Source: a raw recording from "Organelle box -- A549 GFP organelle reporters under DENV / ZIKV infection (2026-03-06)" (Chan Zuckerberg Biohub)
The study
Live human A549 lung adenocarcinoma cells, each well carrying one GFP-tagged organelle marker, were imaged in 3D every 6 h on a spinning-disk confocal. Conditions were two uninfected wells, Dengue virus and Zika virus. The collection allows organelles and cell shape to be compared across conditions.

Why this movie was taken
It is one of 17 uninfected control fields for the ATG101 marker (this one from well A4), for comparison with 9 Dengue and 8 Zika fields. It was not chosen for what it shows and may be uneventful. Left panel: GFP-tagged ATG101, a marker for autophagosome formation sites, as a maximum projection that may not span the whole cell depth; reduced in size, gamma 0.7, fixed contrast, brightest parts can saturate. Right panel: label-free phase of the same field, one plane. No nuclear, membrane or infection channel is shown. Scale 0.353 µm per pixel. Only 4 frames, at 0, 6, 12 and 18 h after the first; cells can move, divide or detach unseen between them. Bleaching, drift and focus were not corrected.

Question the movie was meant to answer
Without virus, how is the ATG101 signal distributed within cells, and do it, cell shape or cell coverage change over 18 h?

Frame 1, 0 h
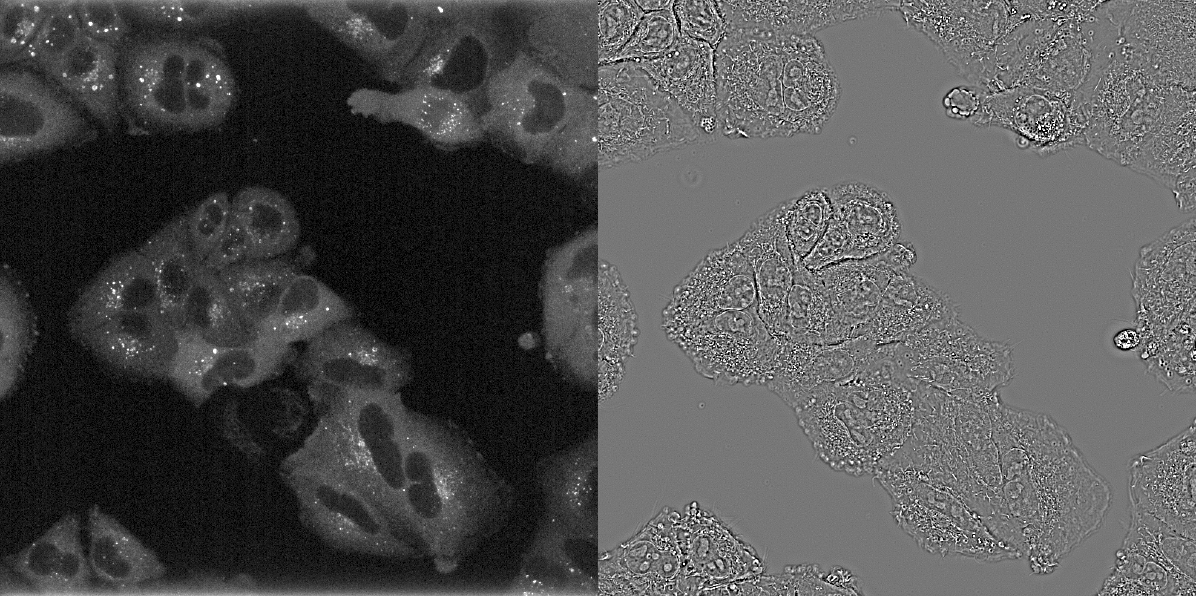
These A549 cells, an epithelial line from human lung adenocarcinoma, carry GFP-tagged ATG101, a subunit of the ULK1 complex with ULK1, ATG13 and FIP200. In other work, ATG101 binds and stabilises ATG13 (PMC3330011), and when nutrient signalling through mTORC1 falls, the complex gathers from the cytosol onto ER-associated sites where autophagosomes begin. Diffuse signal therefore reports the soluble reserve, and puncta report candidate initiation sites. This uninfected field asks how that balance, cell shape and coverage behave over 18 h without virus.

At the start, the cells are spread and adherent in cohesive islands with open substrate between them, covering about 60% of the field. Most ATG101 is soluble, filling the cytoplasm and largely excluded from nuclei, while puncta cluster beside the nuclei in many cells. That suggests basal autophagy in a region probably rich in ER, Golgi and lysosomes, but one frame cannot measure flux, and some puncta may be aggregates or GFP held in lysosomes. Reporter level differs between neighbours: one cell in the central island is nearly dark yet looks intact and spread in phase, so it probably expresses little or no reporter. Its faint signal suggests autofluorescence contributes little to the bright puncta elsewhere. One cell on the upper-right island already looks abnormal: its body is contracted and granular, crowded with puncta around a centre with no clear nuclear shadow, and it extends a protrusion ending in a blebbing bulb. It may be stressed or losing adhesion. A separate rounded body about 9 µm wide beside the right-edge cells is too small for a whole cell and is probably a fragment.

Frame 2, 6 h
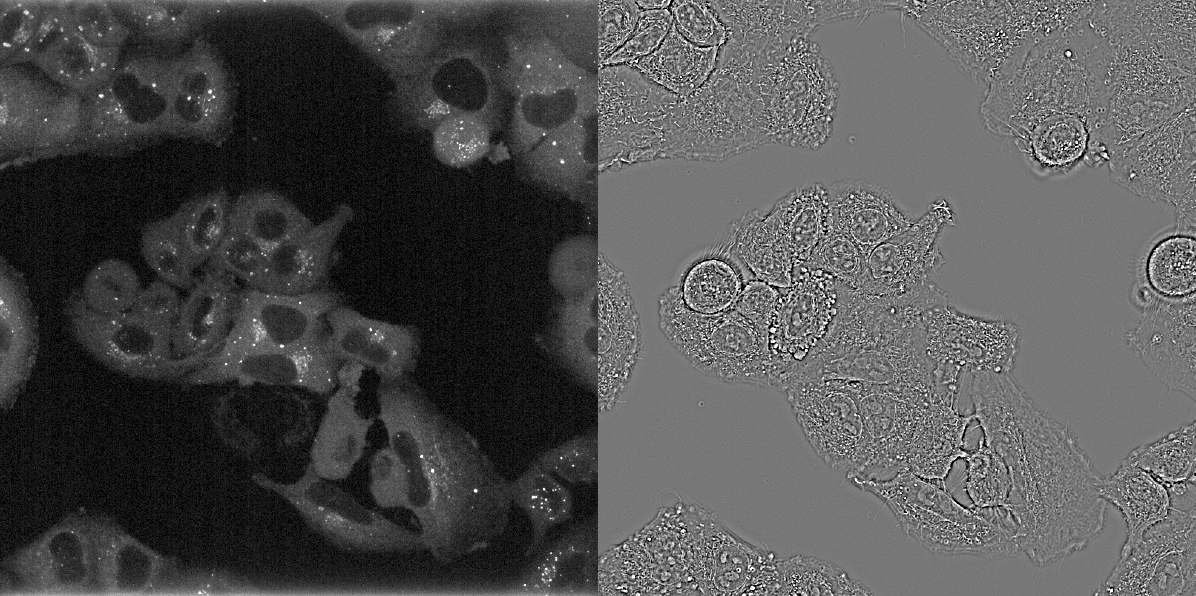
Some cells are rounding up while the islands rearrange, which fits cycling, motile cells better than general stress; coverage has risen only slightly, from about 60% to 64%. Three spheres about 20 µm wide now stand out in phase, probably cells in or near mitosis for the two smoothest, although detachment is possible without a DNA marker. In the sphere at the right edge, ATG101 is even, with no clear nuclear shadow and no distinct puncta; nuclear envelope breakdown would mix it this way. The sphere on the central island's left side is also puncta-poor, with only a faint central shadow. Fewer puncta would fit work in which CDK1 represses initiation in mitosis (PMC7138195), although another study found that CDK1 phosphorylation of ULK1 and ATG13 promotes mitotic autophagy (PMC7282624). The sphere on the upper-right island, probably the contracted, blebbing cell seen there earlier, keeps many puncta, so rounding alone does not erase them, and its earlier state makes mitosis a weaker reading.

Within the central island's lower end, two compact, puncta-poor cells lie where a broad cell with puncta was, with gaps around them. Their nuclear shadows are small and shallow, as expected of newly re-formed nuclei, so they are probably recent daughters, but no division was seen. Most spread cells retain perinuclear puncta and a soluble pool, so there is no field-wide ATG101 recruitment. The nearly dark cell remains spread, supporting low expression, and phase now resolves two touching nuclei within it.

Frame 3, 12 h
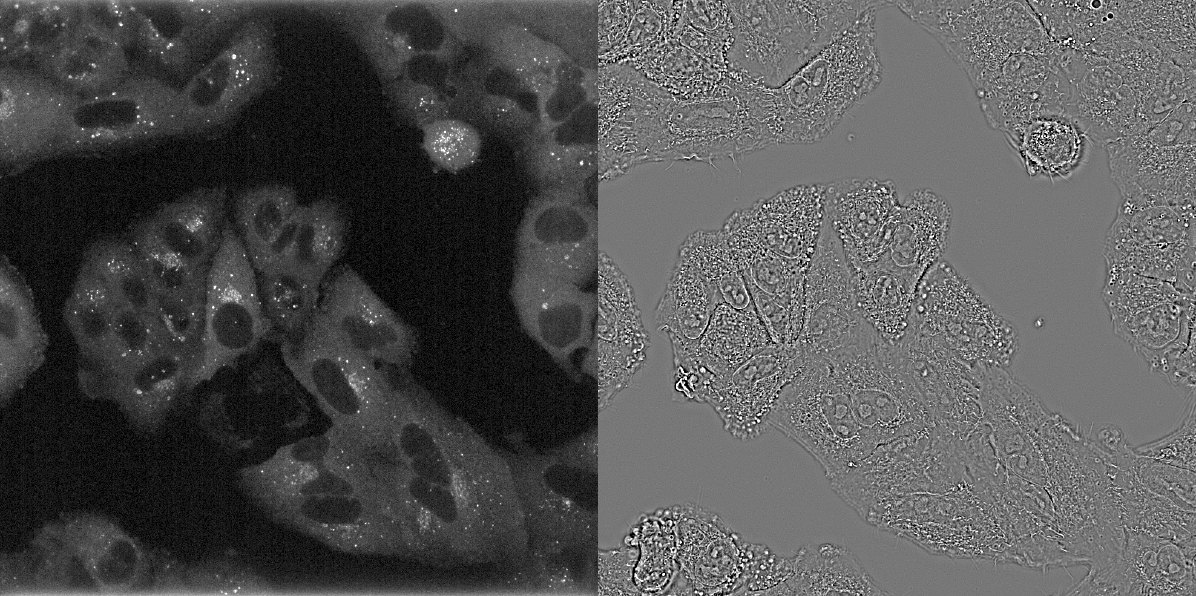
Most cells that had rounded or contracted appear to have re-spread, and the island's lower end has healed into a continuous sheet that now joins broadly with its lower-right neighbours, where there was only a narrow contact at 6 h. Coverage has risen from about 64% to 72%. The gaps around the two compact cells have closed, and broad cells there now carry puncta beside full-sized nuclear shadows. If those two were daughters, they have probably rebuilt adhesions and resumed ATG101 assembly after mitosis, though I can't trace identities across 6 h. Where the right-edge sphere sat, two flat cells with clear nuclear shadows now lie on either side of a straight border, which fits mitosis followed by nuclear re-formation, although a spread neighbour was already there at 6 h. The sphere on the central island's left side has also given way to spread cells, with seven nuclei in that end against six cells before, which allows for one division. Shape change continues elsewhere: a cell in the lower-left group has contracted to a dense, sharply bordered form.

The upper-right sphere differs: a rounded cell remains there, crowded with puncta, its surface rough in phase, while its soluble ATG101 is nearly unchanged. If it is the same cell, that is too long for normal mitosis, so a mitotic reading is unlikely; arrest, detachment or death fits better. Elsewhere the soluble pool and perinuclear puncta persist, without field-wide recruitment.

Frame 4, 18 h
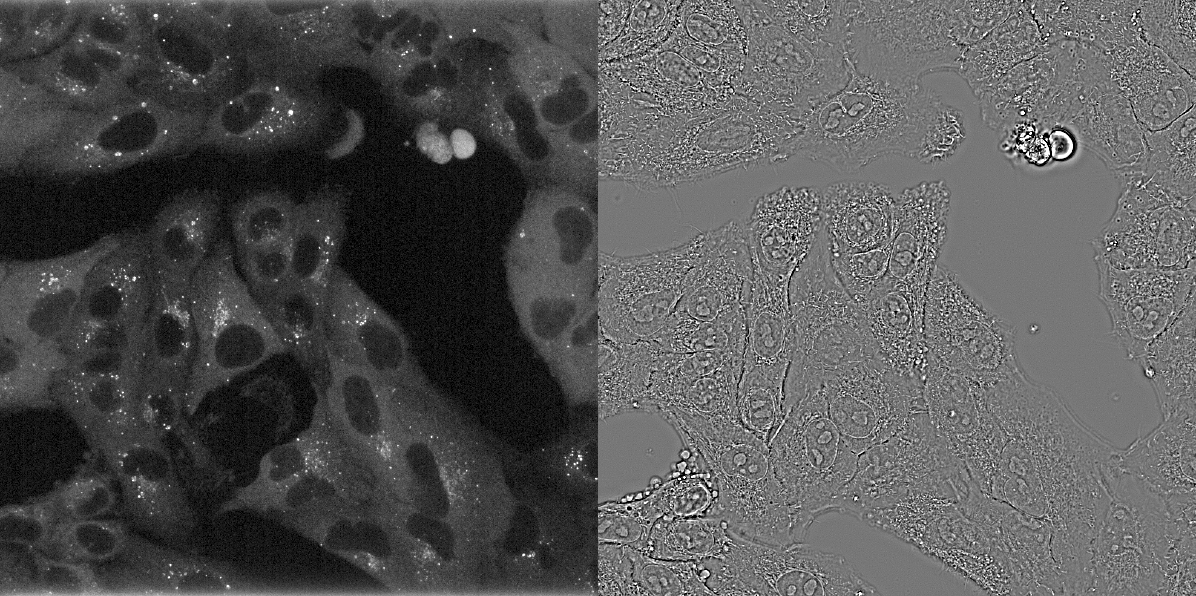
The islands are merging as cells migrate and spread across open substrate, and coverage makes its largest rise, from about 72% to 84%. The central island has joined the cells to its left and now extends to those below, reducing the gap between them. From the upper-left island, a cell has pushed a thin sheet into the gap toward the upper-right island, edged by a ruffled, ATG101-containing crescent. Division may contribute too, but none was seen.

In the cell beside the nearly dark one, which I can follow from 12 h, ATG101 stays clustered on the same side of the nucleus. In other work, ATG13, its partner, stays at an individual initiation site for only about 3 min (PMC7138195), so this cluster is probably a long-lived juxtanuclear zone where sites are renewed, or aggregates or lysosomal GFP. Its neighbours likewise keep puncta and a soluble pool.

At the upper-right island, two bright bodies, one smooth and one lumpy, replace the puncta-rich sphere. Their signal is mostly even, and in the smooth one it is about twice the sphere's soluble level. If they came from that cell, fragmentation favours apoptosis-like death over prolonged mitosis, though no death marker confirms it. Loss of puncta probably reflects collapse and compaction, not autophagy control.

Across 18 h, then, coverage rises and cell shape is remodelled locally, without sustained field-wide ATG101 recruitment: puncta stay at roughly 11 to 13 per 1,000 µm² of cell area, and the typical soluble signal stays within about 10%.

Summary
ATG101 is a ULK1-complex subunit; in other work, low mTORC1 signalling gathers this complex onto ER-associated sites where autophagosomes begin. In these uninfected cells, most ATG101 remains soluble in the cytoplasm, with perinuclear puncta in many cells, consistent with basal autophagy. At 0 h, cells form separate cohesive islands. At 6 h, some are spherical and gaps open within the central island; the right-edge sphere's even ATG101 fits mitosis, and two compact, puncta-poor cells with small, shallow nuclear shadows may be daughters. By 12 h, most rounded cells have given way to spread ones, and the central island's gaps have closed as it joins broadly with its lower-right neighbours. At the upper-right island, a contracted, blebbing cell at 0 h is followed by a sphere at 6 h, a rough, puncta-rich round cell at 12 h and bright bodies, one smooth and one lumpy, at 18 h. If these are one cell, it probably died. By 18 h, migration and spreading, perhaps with division, have also joined the central island to cells on its left and below.

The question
Within one field, this movie answers it largely. All four frames show a soluble, largely nucleus-excluded ATG101 pool plus perinuclear puncta, varying between cells, with no sustained field-wide recruitment: puncta stay at roughly 11 to 13 per 1,000 µm² of cell area, and the typical soluble signal changes by no more than about 10%. Local differences occur in rounded cells, most clearly at 6 and 12 h, and in the bright bodies at 18 h. Cell shape changes locally, and much of the rounding appears reversible. Coverage rises from about 60% to 64%, 72% and 84%, most obviously where the central island meets its neighbours. A second field from this well and one from the other uninfected well behave similarly, with about 12 to 15 puncta per 1,000 µm² and coverage rising from 62% to 86% and from 46% to 77%. Six-hour gaps hide divisions and short-lived puncta. Without an autophagosome or lysosome marker, the movie cannot show flux, or whether each punctum is an initiation site. Three fields still cannot establish the full uninfected range.

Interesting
1. Nuclei stay darker than cytoplasm in spread cells throughout. GFP-ATG101 alone might be small enough to enter slowly, so exclusion could mean it is bound into larger ATG13-containing complexes, or actively exported. I am confident of the exclusion, not its cause. ATG13 knockout, native-size fractionation and an exportin inhibitor would separate these.

2. The nearly dark area shows two touching nuclei in phase from 6 h onward, while staying dim. At 0 h only one outline is clear, with a deep crease that could be a fold or two overlapping nuclei. At 6 and 12 h one faint cytoplasmic halo surrounds both nuclei and no border separates them, so a binucleate cell is more likely than two daughters. My confidence is moderate. Frequent imaging with DNA and membrane markers, then reporter genotyping, would test this.

3. At 18 h, a crescent of ATG101-containing cytoplasm lies beyond the upper-left island. In phase it coincides with a ruffled edge on a thin sheet continuous with the nearest cell, so a thick leading ruffle is more likely than a separated fragment. I am fairly sure of the connection but unsure of its fate. Minute-scale imaging with membrane and actin markers would tell.

